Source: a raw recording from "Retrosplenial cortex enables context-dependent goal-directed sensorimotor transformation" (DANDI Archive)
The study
Thirsty head-fixed mice learn to lick for water after a whisker deflection in only one of two background noises. The authors ask how context changes cortical activity from sensation to movement. In some sessions a blue laser is aimed at one cortical site per trial, to excite inhibitory neurons (VGAT-ChR2) or as a light-only control.

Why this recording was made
One of many sessions, not chosen for content. Awake mouse PB206, probably without ChR2 (line inferred), jRGECO1a (brighter: more population calcium; blood volume also alters brightness). Widefield dF/F of left dorsal cortex through the skull, one panel; anterior right, lateral up, midline at bottom. Top right corner is outside the brain. Four 5 s trials in brown noise are joined, with jumps at 5, 10 and 15 s; 0.1 s per frame (5 raw frames averaged). Whisker deflections: 6.0 and 16.0 s; no-stimulus trials: 1.0 and 11.0 s; no lick responses recorded. Laser (x from left, y from top): 1-2 s (16%, 31%), 6-7 s (72%, 31%), 11-12 s (61%, 74%), 16-17 s (16%, 46%). A bright spot under the laser would be an artefact. Approximate atlas positions: whisker S1 (36,42), whisker S2 (34,26), whisker M1/M2 (70,81), retrosplenial (43,90). No haemodynamic, motion or bleaching correction; pixels 27.8 µm, enlarged 2x.
Question: does brightness change around whisker deflection or laser light, where and when, and how do trials with and without deflection compare?

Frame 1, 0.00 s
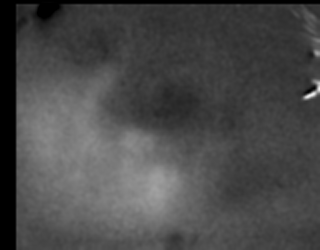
The cortex is already active before any stimulus. jRGECO1a, a red calcium indicator, is brightest over posterior and medial cortex, with a peak between whisker S1 and retrosplenial on one side and whisker M1/M2 on the other, probably limb or trunk somatosensory cortex. Lateral cortex just in front of whisker S1, probably face or forelimb cortex, is dim, and frontal cortex, including whisker M1/M2, is fairly low. This pattern fits spontaneous activity in an awake mouse, perhaps tied to posture or movement, but one frame cannot separate that from slow blood-volume change.

The view covers the left dorsal cortex, where each pixel pools calcium in many neurons and their processes. In mice generally, a whisker deflection drives brainstem and thalamus, then whisker S1 and S2 within tens of milliseconds, and whisker motor cortex shortly after. In this task, background noise tells the mouse whether that input predicts water, so the sensory response may be similar while its passage to licking circuits differs.

The four trials will test whether deflection evokes a whisker S1/S2 response that no-stimulus trials lack. Because ChR2 is probably absent, blue light should not recruit inhibitory neurons, so a spot at the laser site would be optical. The whole-cortex baseline must be judged first, since it could hide a small evoked response.

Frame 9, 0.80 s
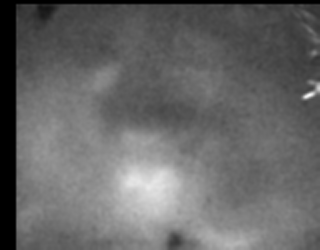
The mouse's cortex produces a spontaneous burst before any laser and in a trial with no deflection. Between 0.1 and 0.3 s the medial patch, probably hindlimb or trunk S1, brightens sharply, with a small peak at its posterolateral edge, and then stays high to 0.8 s. A small lateral patch near whisker S2 and a strip of medial frontal cortex close to the midline rise with it, while whisker S1 shows no comparable focal peak. Onset within about 0.2 s suggests neuronal calcium, since blood-volume changes usually build more slowly; later haemodynamics could still add to the plateau.

Linked body-S1, S2-region and medial frontal activity suggests a limb or postural movement, with sensory feedback and motor signals active together. Slight edge changes outside the brain would fit movement, but no behaviour is shown. The dim lateral territory and frontal cortex then rise more gradually, suggesting spread or general arousal. The 1 s laser will therefore fall on an elevated, uneven baseline.

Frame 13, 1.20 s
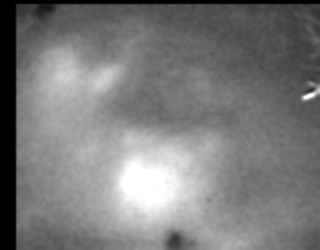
The cortex enters a second, stronger phase of activity around laser onset, although no whisker is deflected. Presumed hindlimb or trunk S1 was already climbing again from 0.8 s; by 1.2 s its display saturates and activity extends anteriorly. The elongated patch near whisker S2 rises too, while whisker S1 stays comparatively dim and the medial frontal strip dips slightly.

A new posterolateral patch appears at 1.1 s within half a millimetre of the laser aim point, behind auditory cortex, and by 1.2 s stands about 3% above its surroundings. Blue light makes jRGECO1a itself brighten transiently, independently of calcium (PMC4846379), so photoswitched indicator is the better explanation for this patch. Its build-up over 0.2 s need not mean firing. A response to the sight or sound of the laser could lie beneath it.

Scattered light may also lift the S2 region, just over 1 mm away, but not body S1 nearly 4 mm off, whose rise began earlier and is probably neuronal. S2-region brightening alone therefore cannot be taken as a whisker response.

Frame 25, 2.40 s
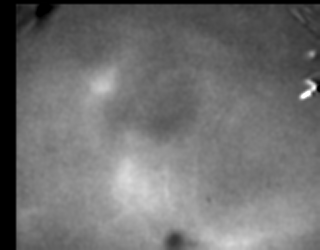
The mouse's cortex reaches the peak of this no-stimulus burst near 1.6 s and then mostly recovers. Brightening spreads posteromedially, probably into visual cortex, and the auditory and S2 regions rise as the presumed trunk or hindlimb S1 stays saturated. All weaken by 1.8 s with the laser still on, so this broad component follows cortical activity rather than steady light.

Within it, the laser site keeps a nearly constant excess of about 3% over its surroundings until 2.0 s, then loses it over 0.3 to 0.4 s once the laser is off. A step, a flat plateau and a short decay fit calcium-independent photoswitching of jRGECO1a (PMC4846379); firing would be expected to wax and wane with the burst. The mouse may also see or hear the laser, so some evoked visual or auditory activity remains possible.

Medial frontal cortex near the midline brightens again from 1.4 s and outlasts the burst, perhaps continuing motor or arousal activity. By 2.4 s, as the surrounding signal fades, the compact focus between the whisker S2 and S1 positions stands out again, perhaps from self-generated whisker or facial movement. Local activity there can therefore persist without a deflection.

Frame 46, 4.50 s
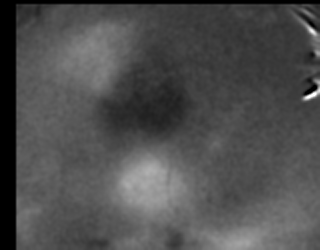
The mouse's cortex produces another spontaneous burst with neither deflection nor laser. From 2.6 to 3.2 s the presumed trunk/hindlimb S1 brightens again and activity extends anteriorly, probably into forelimb S1, while a weaker patch rises in lateral cortex in front of whisker S1. By 3.4 s it has contracted to a compact medial focus that fades slowly. This sequence fits limb or postural movement with sensory feedback, though no behaviour is shown.

At 4.0 s auditory cortex and the S2 region light up together within 0.1 s, as body S1 brightens again; the auditory patch peaks at 4.3 s and weakens by 4.5 s. With the laser off for 2 s this must be neuronal or vascular, and its speed favours firing, perhaps to a sound or movement. It lies about 1 mm anterolateral to the earlier laser-site glow, so it is a different territory and does not explain that glow.

Whisker S1 and cortex just anterior to it end darkest as most of the cortex dims. Reduced firing is possible, but increased blood volume after the bursts could also absorb light; a thin, vessel-like line darkening across the medial focus would fit, though slight motion could produce it too.

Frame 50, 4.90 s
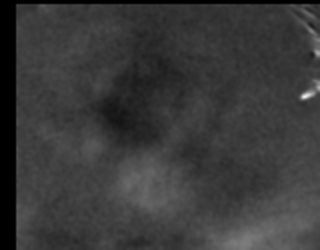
The mouse's cortex settles as this first no-stimulus trial ends, with no new burst. The posterolateral patch, probably auditory cortex, loses most of its signal by 4.7 s and is nearly gone by 4.9 s, leaving a brief small remnant near whisker S2. The presumed trunk/hindlimb S1 focus fades more gradually in place, probably as firing wanes and jRGECO1a slowly releases calcium. Medial frontal cortex near the midline still outlasts the rest, perhaps reflecting continued arousal or motor activity.

The low region deepens at 4.6 s, then its anterior part partly recovers, leaving the deepest trough at whisker S1. Low firing or delayed blood-volume absorption could both explain this. The vessel-like line fades with the medial focus, so it may simply be a vessel masking calcium signal rather than evidence of rising blood volume, as I suggested earlier.

Across this trial, whisker S1 showed no clear focal peak of its own, a useful comparison for the deflection trial, which starts after the splice.

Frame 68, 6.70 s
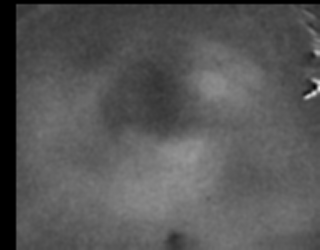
The mouse's orofacial cortex launches a strong burst just before deflection, and deflection itself brings no clear whisker S1 response. At 5.9 s, after a lull, calcium rises about 4% at the atlas position of tongue/jaw S1, with a partner at tongue/jaw M1; both stay high through 6.1 s. A weaker version appeared at 5.5 s. Because neither deflection nor laser had begun, the burst is spontaneous, perhaps tied to a mouth movement, though no behaviour is shown. In the next 0.3 s whisker S1 changes by 1% or less, within its spontaneous fluctuations, and S2 hardly at all.

By 6.3 s tongue/jaw S1 has fallen sharply. In a related task, orofacial cortex is briefly suppressed after a whisker stimulus (PMC8285666), but this burst could equally have ended by itself. A focus then glows just in front of whisker S1 at 6.3 to 6.4 s, much like a pre-deflection patch at 5.2 s, and is gone by 6.5 s.

From 6.1 s a steady excess of about 1.5% persists near the laser aim point, fitting calcium-independent photoswitching of jRGECO1a (PMC4846379) beneath the shifting activity. Presumed trunk/limb S1 and posterior cortex brighten by 6.7 s as edges shift, suggesting body movement, though motion could distort brightness.

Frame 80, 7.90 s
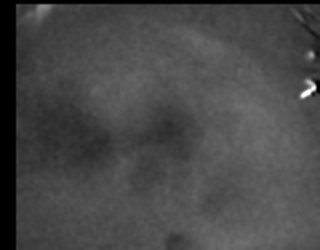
The mouse's cortex completes a second, body-linked burst about 1 s after deflection, then falls quiet. By 6.9 s the presumed trunk/hindlimb S1 brightens into a band reaching toward forelimb S1, alongside a focus near whisker S2 and medial frontal cortex. A similar set of areas was active in the no-stimulus trial, so this probably reflects movement or arousal rather than the deflection itself.

The anterolateral patch remains at 7.1 s, just after the laser ends, and fades by 7.3 s. Scattered laser light would have vanished at once, but photoswitched jRGECO1a relaxes over a few tenths of a second, as at the first laser site. This tail therefore cannot be read as neuronal calcium, although the patch was also part of shifting orofacial activity.

The S2-region focus fluctuates through 7.5 s as the body-S1 signal wanes. By 7.9 s posterior cortex, probably visual or parietal, darkens sharply; reduced firing or blood-volume absorption could contribute. Whisker S1 has lightened relative to its surroundings, too late for a direct sensory response, and the trough now lies mainly anterior to it.

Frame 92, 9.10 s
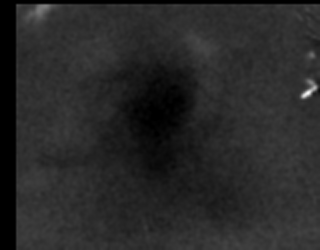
The mouse's cortex switches to rapid, local fluctuations 2 to 3 s after deflection, with the laser off. At 8.3 s activity rises lateral to whisker S1 and in a compact patch just in front of it, probably facial or anterior whisker S1. By 8.5 s a separate focus sits at about whisker S1 itself, so this area can activate without a deflection. The anterior patch is dark at 8.7 s, bright and rounded at 8.9 s, and part of a deep trough reaching whisker S1 at 9.1 s.

These reversals within 0.2 s are too fast for blood volume alone. They fit neurons alternating between synchronous firing and near-silence, as mouse barrel cortex does in quiet wakefulness, though small facial movements are possible. Posterior cortex also recovers by 8.3 s, so its 7.9 s darkening was probably reduced firing rather than blood absorption. The slower dimming of the whole cortex after 8.5 s could reflect falling arousal or haemodynamics.

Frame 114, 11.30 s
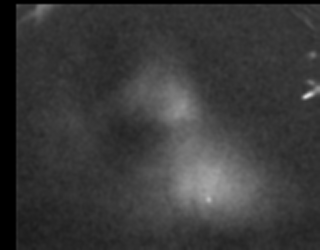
The mouse's cortex changes state before the laser, with no deflection nearby. By 9.5 s calcium rises in presumed tongue/jaw or face cortex and in a band reaching frontal motor cortex. By 9.8 s it has moved forward, leaving a separate patch just medial to whisker S1, and it surges again at 9.9 s. This repeats the orofacial pair that began at 5.9 s before the first deflection, strengthening the case for spontaneous mouth or face-related activity.

After the splice, a focus rises just in front of whisker S1 with a faint partner near whisker M1/M2 at 10.2 s. By 10.6 s it covers whisker S1 while anterior lateral cortex stays very dark, so a clear S1 focus can arise without deflection, perhaps from self-generated whisking.

With the laser on, a broad glow appears close to the aim point by 11.1 s and stands about 3% above its surroundings from 11.2 s. This step fits photoswitching of jRGECO1a, which needs no calcium (PMC4846379). The glow spills over nearby whisker M1/M2, whose brightening here is therefore not good evidence of motor activity. The pinpoint within it, present from 11.0 s, is too sharp for calcium seen through skull and is probably optical. The distant patch in front of whisker S1, brightest at 11.2 s, fits continuing neuronal activity.

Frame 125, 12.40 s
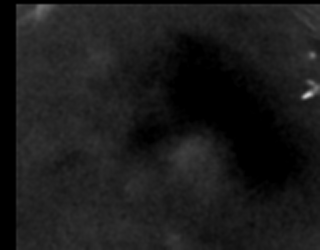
The mouse's lateral and frontal cortex goes through another active phase and then becomes nearly silent, with no whisker deflected. The patch in front of whisker S1 fades by 11.4 s; activity then returns farther forward at 11.5 to 11.6 s as a lateral arc reaching frontal cortex, and by 11.9 s two patches sit side by side within it. This stop-and-start pattern fits neuronal activity, perhaps linked to mouth or face movement. A small focus at the posterior edge of whisker S1 at 11.7 s is again spontaneous.

The glow around the aim point stays in place and holds a nearly level excess of about 3% while the arc comes and goes around it, then has mostly gone by 12.2 s. This independence from neighbouring activity, and the decay over about 0.2 s, fit photoswitched indicator. The pinpoint is weaker at 12.0 s and gone by 12.2 s, as an optical artefact would be.

By 12.2 s a deep trough runs from anterior lateral to frontal cortex, and by 12.4 s it takes in the patch beside S1. It lies mainly beyond the aim point, so lost laser light alone cannot explain it. Its speed suggests synchronous silence, as in the trough at 10.4 to 10.7 s, which needed no laser.

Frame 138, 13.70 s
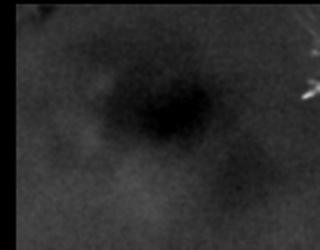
The mouse's lateral and frontal cortex swings from near-silence to strong activity within 0.2 s, with the laser off for over half a second and no deflection. At 12.6 s calcium rises across much of the earlier trough, and a small focus sits at the posterior edge of whisker S1. By 12.8 s a rounded, sharply bounded trough opens just in front of whisker S1 while the lateral-frontal arc stays active, so neighbouring populations can be in opposite states. Blood volume is too slow for this; locally synchronised firing and silence fit better. The reversal also weakens laser offset as the main cause of the trough.

A focus then appears medial to the trough at 13.0 s. By 13.3 s the arc has gone dark and presumed trunk/hindlimb S1 brightens broadly as edges outside the brain change, suggesting a body movement, though motion may alter brightness. That activity fades by 13.7 s, leaving a trough reaching whisker S1 and a weaker one lateral to whisker M1/M2.

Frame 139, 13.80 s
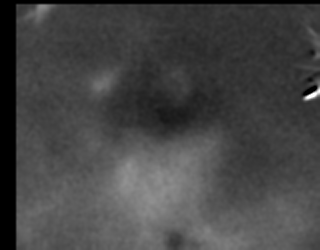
The mouse's cortex launches another body-linked burst within 0.1 s, nearly 2 s after the laser ended and with no deflection. Calcium rises across presumed trunk/hindlimb S1, strongest at its posterolateral edge and reaching anteriorly toward forelimb S1, together with a compact focus near whisker S2 and weaker activity in medial frontal cortex. This is the same set seen at 0.3 and 6.9 s, so it looks like a recurring network state, probably limb or postural movement with its sensory feedback.

Paired bright and dark edges outside the brain now show that something shifted, which supports movement. Displacement could explain the small dark spot near the midline, but not so well a broad rise that follows the body map.

The trough in front of whisker S1 partly fills, with a faint patch appearing inside it, but its core stays low. Whisker S1 shows no focus, so body S1 and the S2 region can activate together without it.

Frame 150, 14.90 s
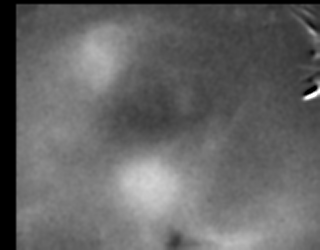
The mouse's cortex sustains the body-linked burst, then recruits posterolateral cortex abruptly, almost 3 s after the laser and with no deflection. By 14.2 s presumed trunk/hindlimb S1 has narrowed from a broad band to a compact focus. It dips at 14.4 s and strengthens again by 14.9 s, more than one calcium release decaying slowly, so firing is probably renewed. Medial frontal cortex near the midline rises with it and stays active, and changing edges outside the brain fit continued movement.

Between 14.7 and 14.9 s a large patch lights up at the atlas position of auditory cortex, reaching the small S2-region focus. This speed suggests synchronous firing, perhaps to a sound the mouse makes or hears. It falls on nearly the same place as the 4.0 to 4.5 s event and, like it, needs no laser; both lie about 1 mm from the laser-site patch of 1.2 s.

Posterior cortex brightens more gradually, as arousal or blood volume could produce. Whisker S1 remains within the partly filled trough, so neighbouring activation does not recruit it.

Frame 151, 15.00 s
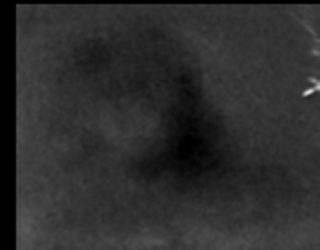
The mouse's cortex starts the second deflection trial in a quiet state, 1 s before deflection and laser. Because two separate trials are joined here, the apparent collapse of the body-S1 and posterolateral bursts is not a real shutdown, and how those bursts ended was not recorded.

jRGECO1a signal is now low almost everywhere. It is lowest in a trough in front of whisker S1, probably forelimb and face cortex, with an arm reaching back toward presumed trunk/hindlimb S1. Synchronous silence, as suggested at 10.6 and 12.2 s, could explain this regional pattern. One frame cannot exclude blood volume, and slow drift or the dF/F baseline could lower the whole field.

Whisker S1 is slightly less dim than the trough, without a clear focus. This calmer start than at 0 s could make an evoked response easier to see, but a rise in the trough might simply be spontaneous recovery.

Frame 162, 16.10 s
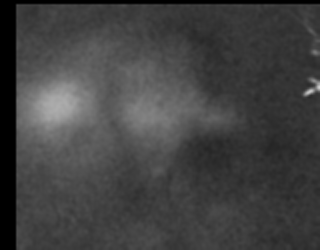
The mouse's cortex shows its most deflection-like pattern so far at 16.1 s, but spontaneous activity and laser light overlap it. At 15.9 s, before deflection, a patch rose just in front of whisker S1; by 16.1 s it is brighter and broader, with S1 at its posterior edge, and reaches toward frontal cortex. The S2 region also rises, by almost 2%, while whisker M1/M2 does not. Whisker S1 itself gains only about 1%, much as at laser onset without deflection at 11.1 s. Evoked input could have boosted a spontaneous event, but it is not separable from one here.

Cortex here had been switching rapidly: active in front of S1 at 15.4 s, largely silent by 15.6 s apart from a small focus near whisker S1, then active in anterior lateral cortex at 15.7 s.

The strong posterior patch sits behind auditory cortex, slightly anterior to the laser aim point, and stands well above its surroundings at once. This fits calcium-independent photoswitching of jRGECO1a (PMC4846379), as at 11.1 s. Its skirt extends beyond a millimetre, so it may add to the S1 and S2 rises. This area also held a deep trough at 15.7 s that was shrinking by 15.9 s, so recovery from silence could contribute.

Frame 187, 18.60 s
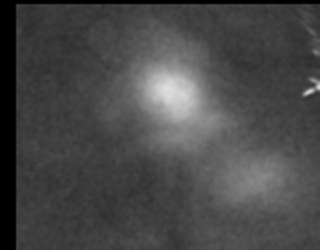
After deflection the mouse's whisker S1 brightens in separate pulses, then the cortex returns to the orofacial-frontal pattern of earlier bursts. S1 dips at 16.3 s, peaks at 16.6 s, dips at 16.8 s, peaks again at 17.0 s and is back at baseline by 17.4 s. These pulses are larger than the rise at 16.1 s and come 0.6 and 1.0 s after deflection, late for a direct sensory response; ongoing fluctuation or self-generated whisking is likelier, with scattered laser light adding a floor.

The laser-site patch reaches a plateau by about 16.3 s, stays level and in place to 17.0 s, and fades over 0.4 s. With the same step, plateau and decay at all four laser sites, I attribute it mainly to photoswitched jRGECO1a.

Meanwhile tongue/jaw and frontal cortex alternates, active at 16.2 and 16.7 s and in deep troughs at 16.4 and 16.9 s. In a related task orofacial cortex is suppressed just after a whisker stimulus (PMC8285666), but here it first rises, and a similar trough at 12.2 s followed no deflection. Activity returns in front of S1 and in frontal cortex at 17.3, 17.8 and 18.1 s, drops at 18.3 s, then surges from 18.4 to 18.6 s. This repeating pair fits linked sensory and motor populations, perhaps during mouth or face movement.

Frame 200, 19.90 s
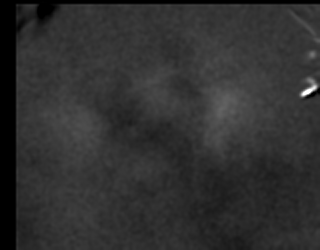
The mouse's cortex shifts from the orofacial-frontal pattern to a body-linked burst, then quiets, more than 2 s after deflection. Between 18.6 and 18.8 s the patch in front of whisker S1 collapses while calcium rises medial to S1 and across presumed trunk/hindlimb S1; the frontal patch lasts slightly longer. By 19.2 s activity spreads into posterior cortex as a modest trough opens in front of S1, reaching its edge and much shallower than the earlier silences. Edge changes outside the brain at 19.0 s fit movement. A weak arc then rises farther forward and fades by 19.9 s.

Such a fast collapse suggests neurons stopped firing together, and shows that jRGECO1a does not force calcium signals to linger for long here. The late S1 pulses up to 17.0 s are therefore better read as renewed firing than as slow decay of one evoked response.

Whisker S1 thus gave no response to deflection that stands out from its own fluctuations in either trial, and similar foci arose without deflection. Since every trial had a laser, aimed at varying sites, these four trials cannot isolate an evoked response.

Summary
The mouse's dorsal cortex generates most of the activity here itself, as jRGECO1a reports population calcium switching between two recurring patterns. In the body-linked pattern, presumed trunk/hindlimb S1 activates with the S2 region and medial frontal cortex (0.3-1.6, 2.6-3.4, 6.9, 13.8-14.9 s). Auditory cortex sometimes joins (4.0-4.5, 14.8-14.9 s). Edge shifts during some bursts suggest movement with sensory feedback, but no behaviour is shown.

In the other pattern, cortex in front of whisker S1, near tongue/jaw S1, activates with a frontal patch (5.5, 5.9-6.1, 9.5, 17.3-18.6 s), perhaps linking mouth or face sensation and movement. This territory also falls nearly silent (10.4-10.7, 12.2, 16.9 s), then recovers within tenths of a second, so neuronal firing explains it better than blood volume.

Whisker input normally reaches S1 and S2 first. After the second deflection S1 brightened in pulses (16.6 and 17.0 s), too late to be clearly evoked. By 19.9 s the cortex is quiet.

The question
For deflection, no clear change. The orofacial burst around the first deflection began at 5.9 s, before it, and the patch in front of S1 at 16.1 s began by 15.9 s. Within 0.2 s of the event whisker S1 rose 0.1% and 1.2% with deflection, and 1.1% and 0.6% without, all within its spontaneous swings. The S2 region rose clearly only in the two trials with a posterior laser, one with and one without deflection. No-stimulus trials also show S1 foci (10.6 s) and stronger bursts (1.2-1.6, 14.9 s).

For light, yes. Each laser site steps up within 0.2-0.3 s, holds 1.5-6% above its surroundings, and fades over a few tenths of a second after laser offset. Similar steps appear in other jRGECO1a mice but not in a calcium-insensitive tdTomato mouse, and blue light switches this indicator without calcium (PMC4846379). The glow is therefore mainly an artefact. Every trial has a laser, so deflection is never isolated.

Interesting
1. Body S1, auditory cortex and medial frontal cortex form nearly the same map at 4.0-4.5 and 14.8-14.9 s, both late in no-stimulus trials. This could reflect movement and its sound, or an unlisted task sound. I am confident of the recurrence, not the cause. Synchronised video and audio, with auditory and limb mapping, would test it.

2. Cortex in front of whisker S1 alternates between activity and sharply bounded troughs (8.7-9.1, 12.6-12.8 s). Local synchronous silence in quiet wakefulness, when slow synchronous fluctuations are known in mouse barrel cortex (PMC6331430), is moderately likely. Electrode recordings there, with haemodynamic correction and facial video, would distinguish it from blood volume or movement.

3. The laser glow has a skirt reaching beyond 1 mm, so it can mimic activity next door: whisker M1/M2 brightens with it at 11.2 s, and S2 possibly at 1.2 and 16.2 s. I am confident of the artefact, less so of how much neuronal response to seeing or hearing the laser hides beneath it. Laser-only trials in mice with calcium-insensitive mApple, and with a calcium indicator that does not photoswitch, would separate these.

